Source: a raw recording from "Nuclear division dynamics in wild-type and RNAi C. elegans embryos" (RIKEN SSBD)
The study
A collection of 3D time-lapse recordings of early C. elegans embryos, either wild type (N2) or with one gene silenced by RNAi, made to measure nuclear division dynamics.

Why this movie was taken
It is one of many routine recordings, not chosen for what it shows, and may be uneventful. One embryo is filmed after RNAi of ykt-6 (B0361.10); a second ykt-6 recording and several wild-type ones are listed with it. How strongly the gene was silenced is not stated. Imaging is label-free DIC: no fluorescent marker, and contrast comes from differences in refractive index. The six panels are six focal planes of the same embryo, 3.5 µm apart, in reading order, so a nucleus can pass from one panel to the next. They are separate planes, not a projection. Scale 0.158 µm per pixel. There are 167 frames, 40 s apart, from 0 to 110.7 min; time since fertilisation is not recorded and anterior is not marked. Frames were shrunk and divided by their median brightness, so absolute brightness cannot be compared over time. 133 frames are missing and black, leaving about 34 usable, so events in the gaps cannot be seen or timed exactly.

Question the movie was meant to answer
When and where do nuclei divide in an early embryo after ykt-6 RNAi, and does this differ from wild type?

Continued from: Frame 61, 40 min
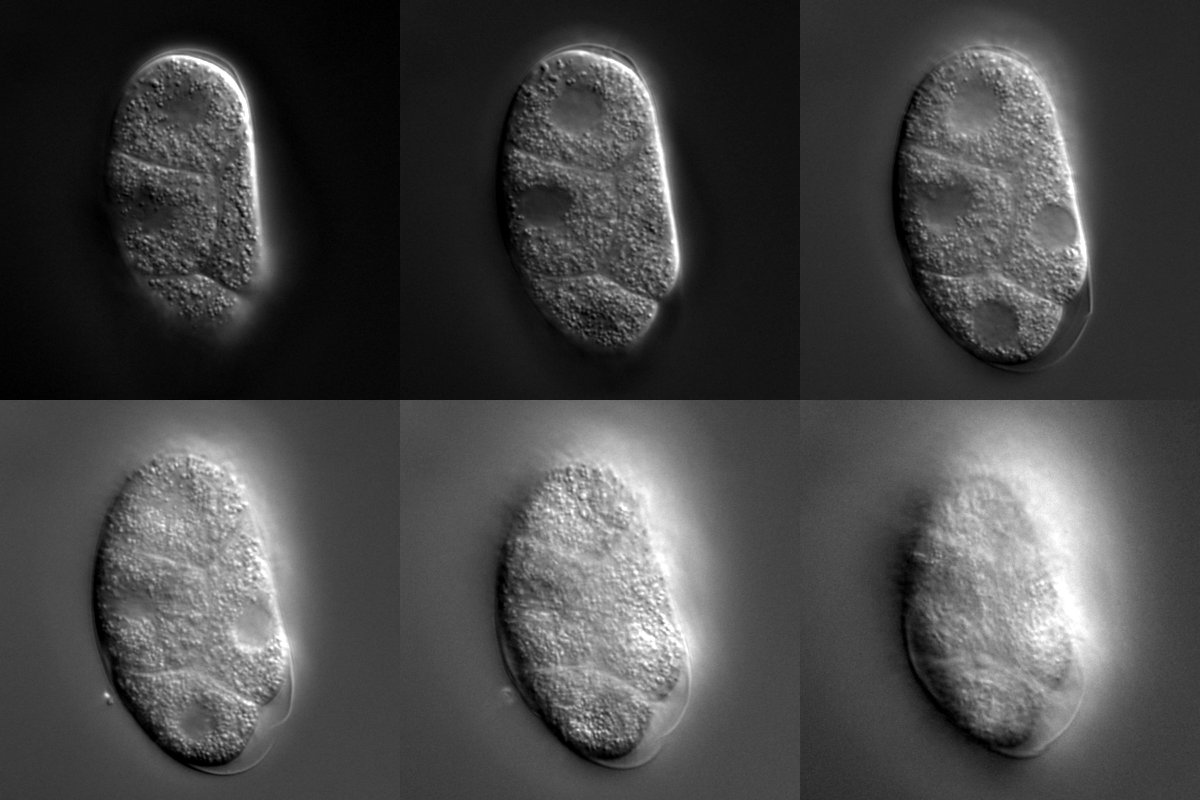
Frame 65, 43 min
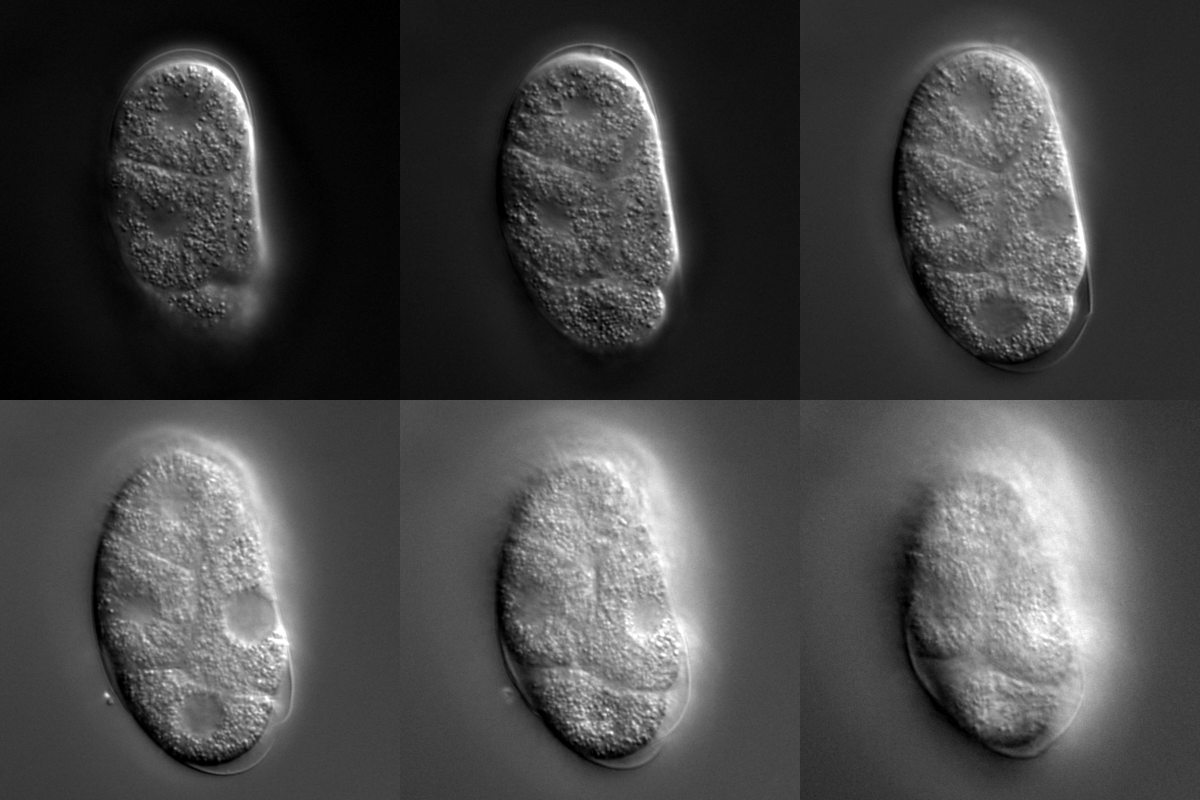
ABa and ABp have entered mitosis almost together, while EMS and P2 remain behind. The large round nuclei of both AB daughters have given way by 43 min to smaller, soft-edged, irregular clear zones, fitting envelope breakdown and early spindle assembly. Clear patches stand out in the shallowest plane, with others several planes deeper in ABp. Each spindle may therefore lie largely along the viewing axis, roughly left–right, as expected when AB daughters divide across the embryo's long axis. No furrow is visible, and one in that orientation would be hard to see.

EMS and P2 keep large, bounded nuclei, with EMS's broader and extending deeper, so both are probably in late interphase or prophase. AB's descendants still lead, but they enter mitosis about 16 minutes after AB cleaved, by which time the AB daughters of wild-type embryos in this series had already divided.

The ABp–EMS contact and the ABa–EMS junction are now clearer, supporting separate cells rather than fusion. Mitotic cortical tension may be rounding the AB cells.

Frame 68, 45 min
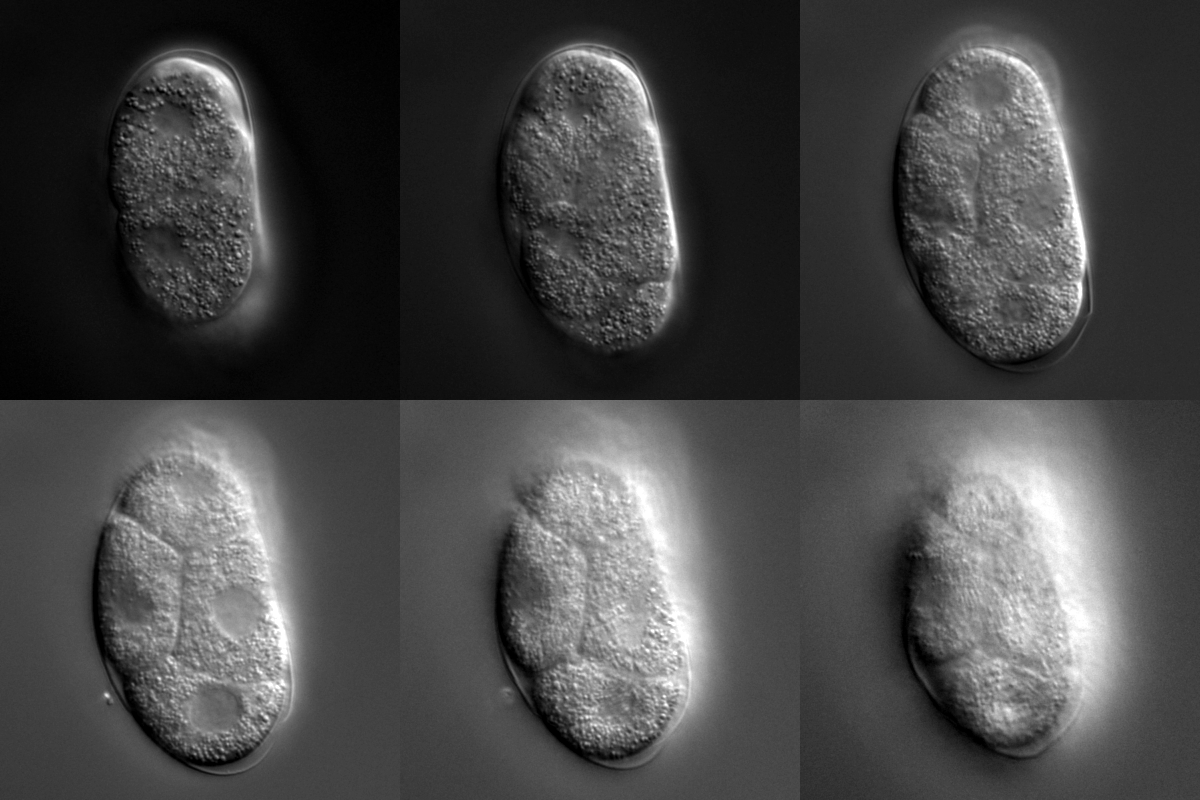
ABa and ABp are now separating into left and right daughters, with their spindles skewed rather than lying straight across the embryo. Each has one clear patch in the shallow planes and another in the deeper planes, lying about 4–5 µm further anterior. The paired separation fits anaphase or telophase, and a new oblique boundary behind ABp's deeper part is probably its cleavage plane. The shallow ABp region has spread back over P2, while the deeper region has shifted forward. ABa's furrow is not clearly resolved.

In wild type, chiral actomyosin flows skew these divisions by about 24–28° (PMC7394549) and place the left daughters anteriorly. A wild-type embryo of this series, filmed in the same orientation, also sets its deeper daughters forward, so the handedness here is normal.

EMS keeps a bounded nucleus, which has moved inward from its outer cortex. Microtubule forces may be centring it before mitosis, making its earlier eccentric position transient. P2 also retains its nucleus, so the AB lead persists, although this division falls 17–18 minutes after AB's, against 13–14 in wild type.

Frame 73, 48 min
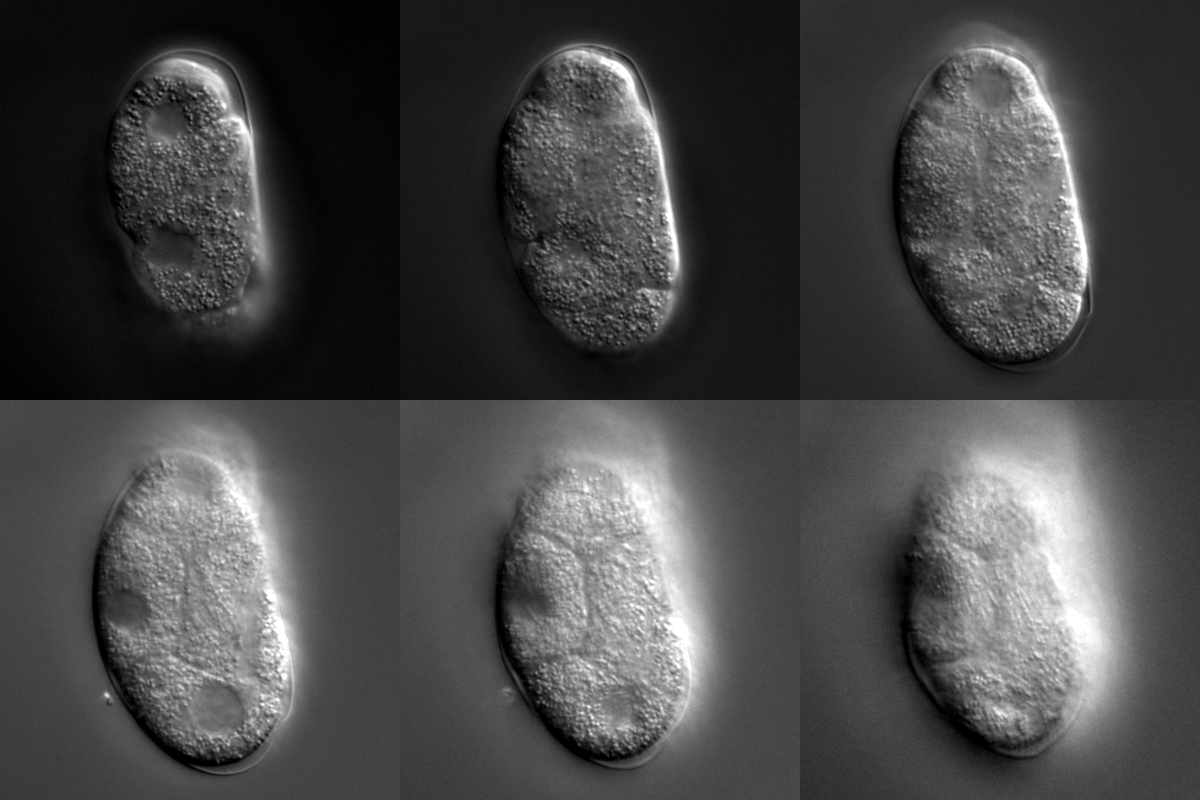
The embryo now has six cells: both AB cells have finished mitosis and rebuilt four daughter nuclei, while EMS has taken its turn to divide. The soft clear patches of 45 min have become rounder, better-bounded nuclei: ABar and ABpr in the shallowest plane, ABal near the anterior tip and ABpl deeper, against its outer cortex. A notch beside ABpr has sharpened by 48 min, probably marking its cleavage from ABpl. Both left nuclei remain anterior to their right sisters, so the chiral skew persisted through nuclear re-formation.

EMS's round nucleus became a long, narrow clear zone along the embryo's axis by 47 min, then lost its outline, suggesting envelope breakdown and a spindle aligned anterior–posterior. In wild type, Wnt and Src signals from P2 set that alignment. No EMS furrow is visible.

P2 keeps a large, bounded nucleus, preserving the AB–EMS–P2 order. The ABpl–EMS boundary has faded in middle planes but remains clear deeper, suggesting tilt rather than fusion. No *ykt-6* defect is evident.

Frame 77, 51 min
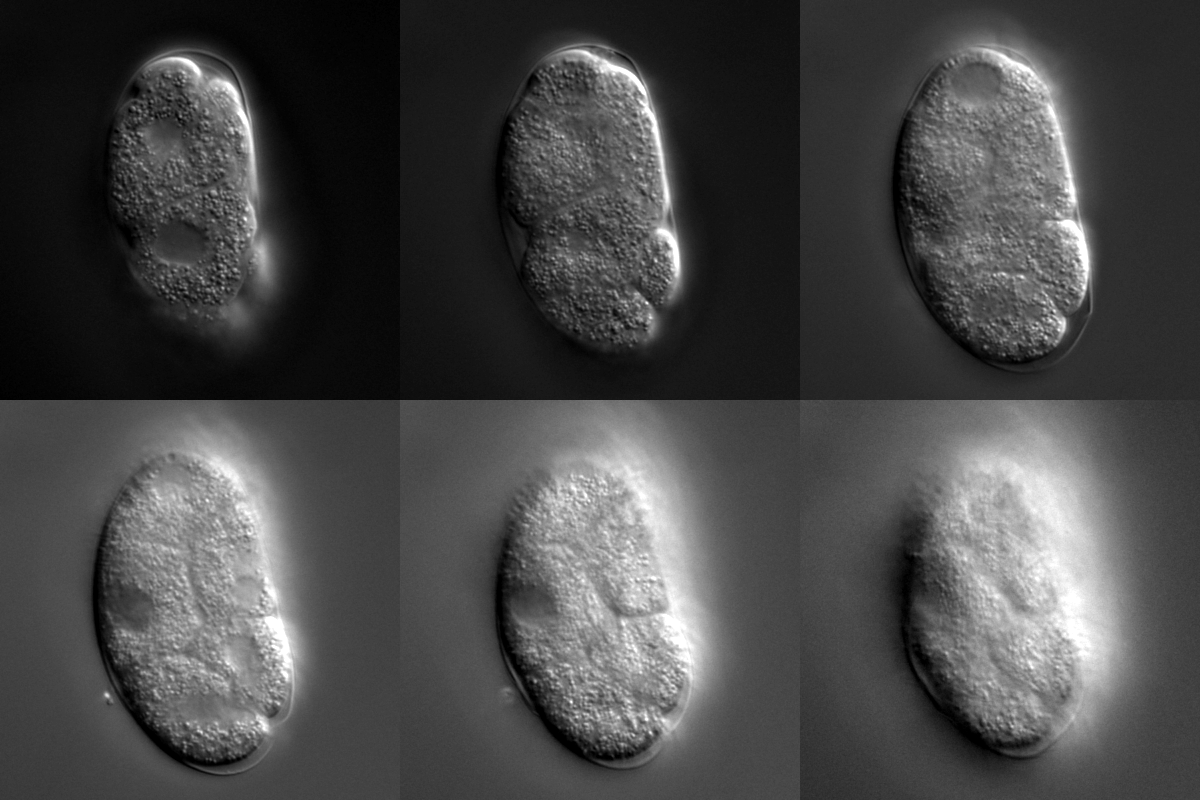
EMS has divided into an anterior MS and a posterior E cell, bringing the embryo to seven cells. A transverse membrane, absent at 48 min, now runs inward from the presumed ventral surface, and a small clear nuclear zone lies on either side of it near the outer cortex. The daughters are therefore separating along the anterior–posterior axis, confirming the spindle alignment inferred earlier. E now bulges outward between MS and P2, with clefts marking both contacts. In wild type, P2's Wnt signal also makes these daughters differ, lowering nuclear POP-1 in E so that it becomes gut; that is not visible here.

P2 is probably starting mitosis last. Its compact round nucleus has become a broad, ragged clear zone lying across the posterior cap, consistent with prophase or envelope breakdown. No P2 furrow is clear.

ABar and ABpr have larger, well-bounded nuclei and a clear boundary between them, as expected in interphase. Division order and cytokinesis show no obvious *ykt-6* defect, but the pace is slow: EMS divides 22–24 minutes after AB, against 17–18 in wild-type embryos of this series.

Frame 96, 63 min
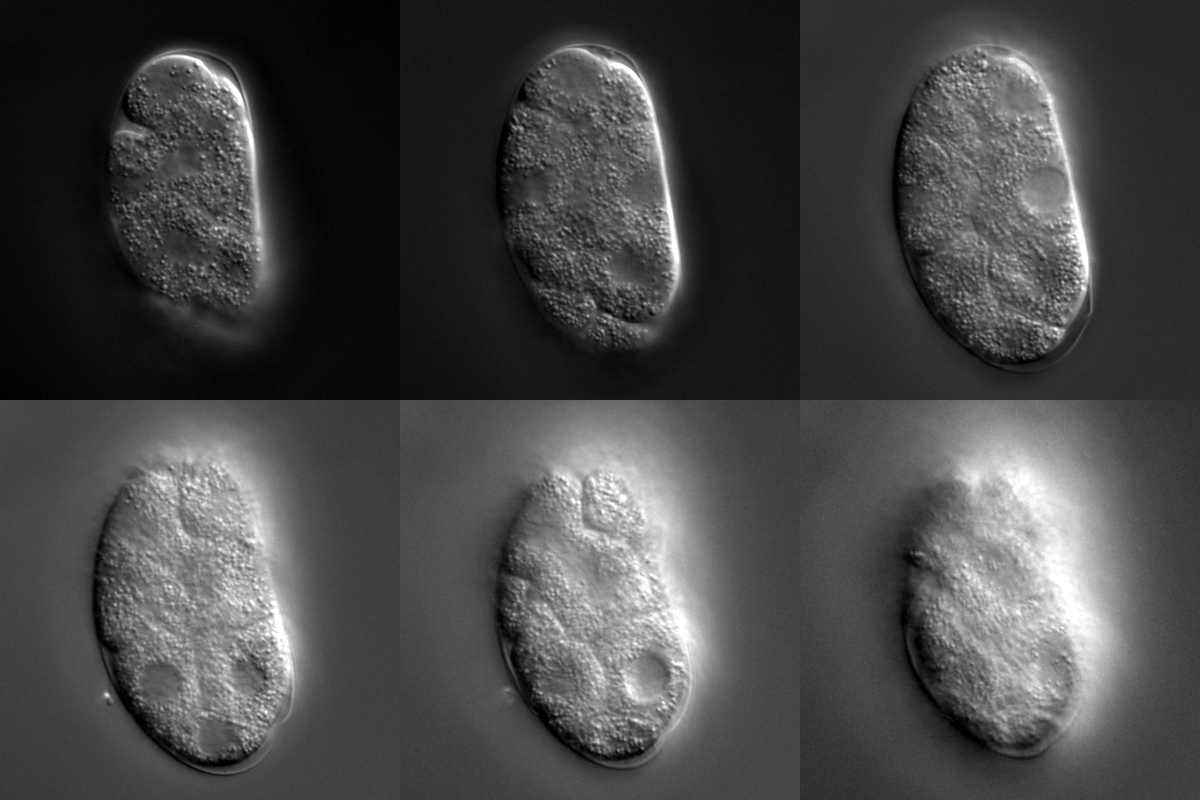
The embryo has completed or is finishing another round in the AB lineage, while MS and E remain between divisions. The large AB nuclei of 51 min have given way to smaller, softer clear zones. A deep cleft in the shallowest plane and a newly outlined small cell near the anterior tip deeper down fit cleavage of the four AB cells toward eight, although the gap hides the divisions and I cannot count every daughter. This falls about 36 minutes after AB's own cleavage, against 27–29 in wild-type embryos of the same series.

P2 has probably divided into C and P3: its broad clear zone is gone, and separate nuclei now lie dorsally and at the posterior tip, with new membranes between posterior cells.

MS and E probably own the two large, sharply bounded ventral nuclei, MS's now in shallower planes and E's deeper. Twelve minutes after birth, interphase or prophase is expected. E's outward bulge has flattened into the ventral surface, probably through post-mitotic relaxation and adhesion. AB thus stays ahead of EMS descendants in the normal order, on a stretched timetable.

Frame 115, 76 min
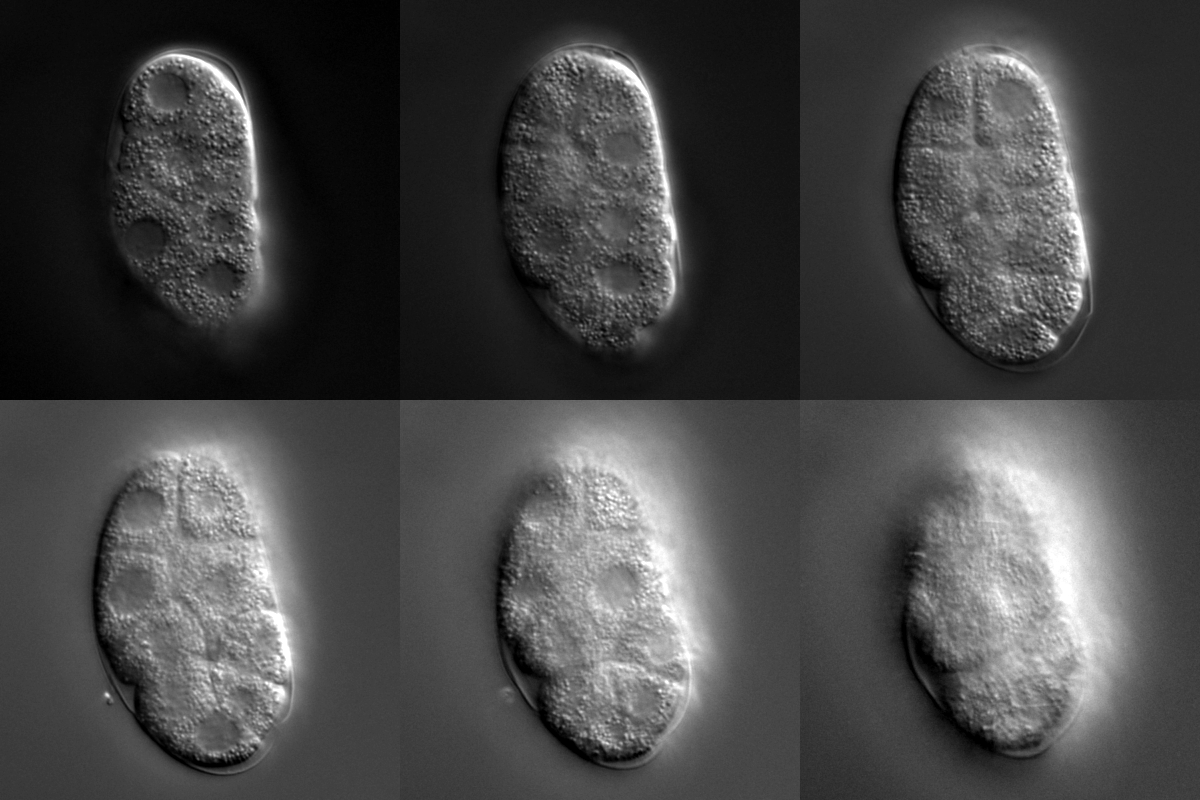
The AB descendants have completed their third round and returned to interphase or early prophase, while the MS and E lineages have probably divided. Large, round nuclei now occupy cells from the anterior tip to mid-embryo in several planes, replacing the small, soft zones of 63 min. Membranes separate the anterior cells clearly. This supports eight AB cells, though I cannot count or name them all.

The large ventral nuclei assigned to MS and E have left their former positions. Smaller nuclei and new ventral boundaries fit their daughters, but the 13-minute gap hides mitosis.

C's dorsal nucleus has also gone, and a deep dorsal cleft spans the middle and deeper planes. C may be dividing, or rounding against its neighbours. A nucleus remains at the posterior tip, probably P3's, as expected for the slower germline cycle.

No ingression marking gastrulation is clear. Continued nuclear re-formation and partitioning still reveal no obvious *ykt-6* defect, although residual protein could explain this.

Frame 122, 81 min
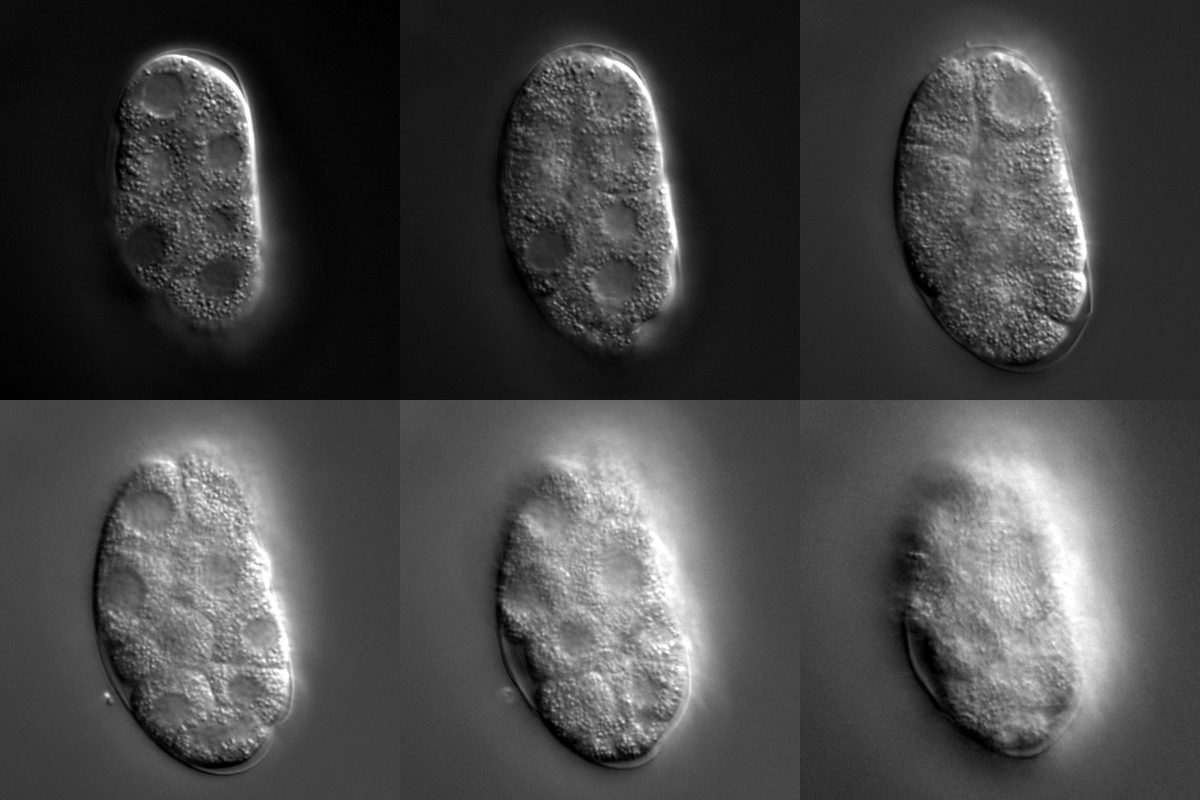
The embryo is mostly rebuilding and enlarging nuclei between division rounds, now with better evidence that the MS and E lineages have divided. Small, round nuclei lie along the ventral side in shallow and deeper planes; several that were faint at 76 min are now well bounded, as expected for young MS and E daughters whose envelopes have re-formed.

AB descendants keep large nuclei, so most are probably in late interphase or prophase. The anteroventral nucleus has left its deeper plane but grown clearer in shallower ones, suggesting movement toward the viewer rather than envelope breakdown.

The posterior-tip nucleus assigned to P3 is no longer distinct there, while two clear zones sit side by side just anterior. They could be C's daughters, with P3 entering mitosis, or C's remaining nucleus beside a displaced P3; no furrow decides. The dorsal cleft has smoothed in the middle planes but persists deeper, fitting cells relaxing after rounding.

No ingression or *ykt-6* defect is evident.

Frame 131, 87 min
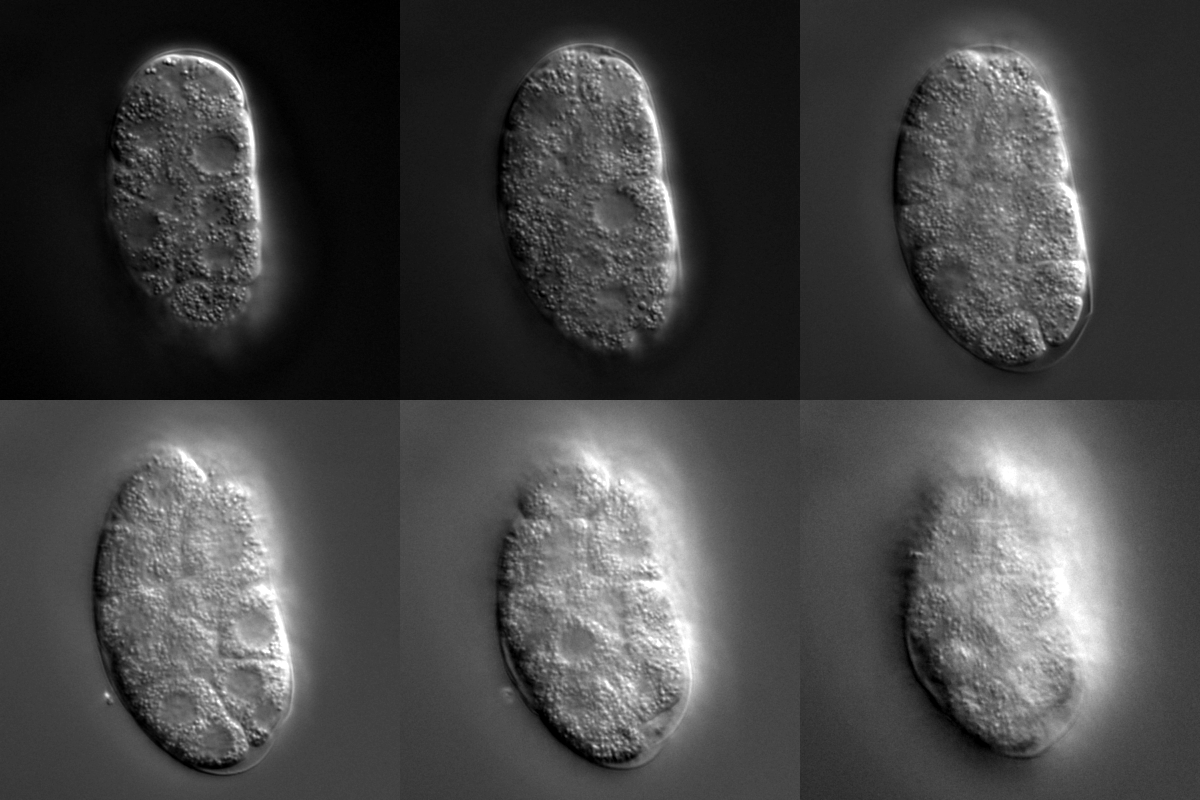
The AB lineage has entered its next division round almost together, taking the eight AB cells toward sixteen. Large nuclei that filled AB cells from the anterior tip to the posterior flank at 81 min have nearly all lost their outlines, leaving soft clear zones that fit spindles or newly re-forming nuclei. New clefts at the anterior end and along the ventral flank in the deeper planes suggest that some cells are already furrowing, though six minutes is long enough to hide most of mitosis. The round falls about 60 minutes after AB's cleavage, against 43–46 in wild-type embryos of this series.

The non-AB cells have not followed. Several ventral nuclei, probably of MS and E daughters, remain round and sharply bounded, and some have enlarged, as expected in interphase or prophase. The lineage-specific clocks therefore remain separate.

At the posterior, sharper membranes now separate cells, and three clear zones replace the earlier two. P3 reappearing beside C's daughters, or a recent division, could explain this. No ingression is evident.

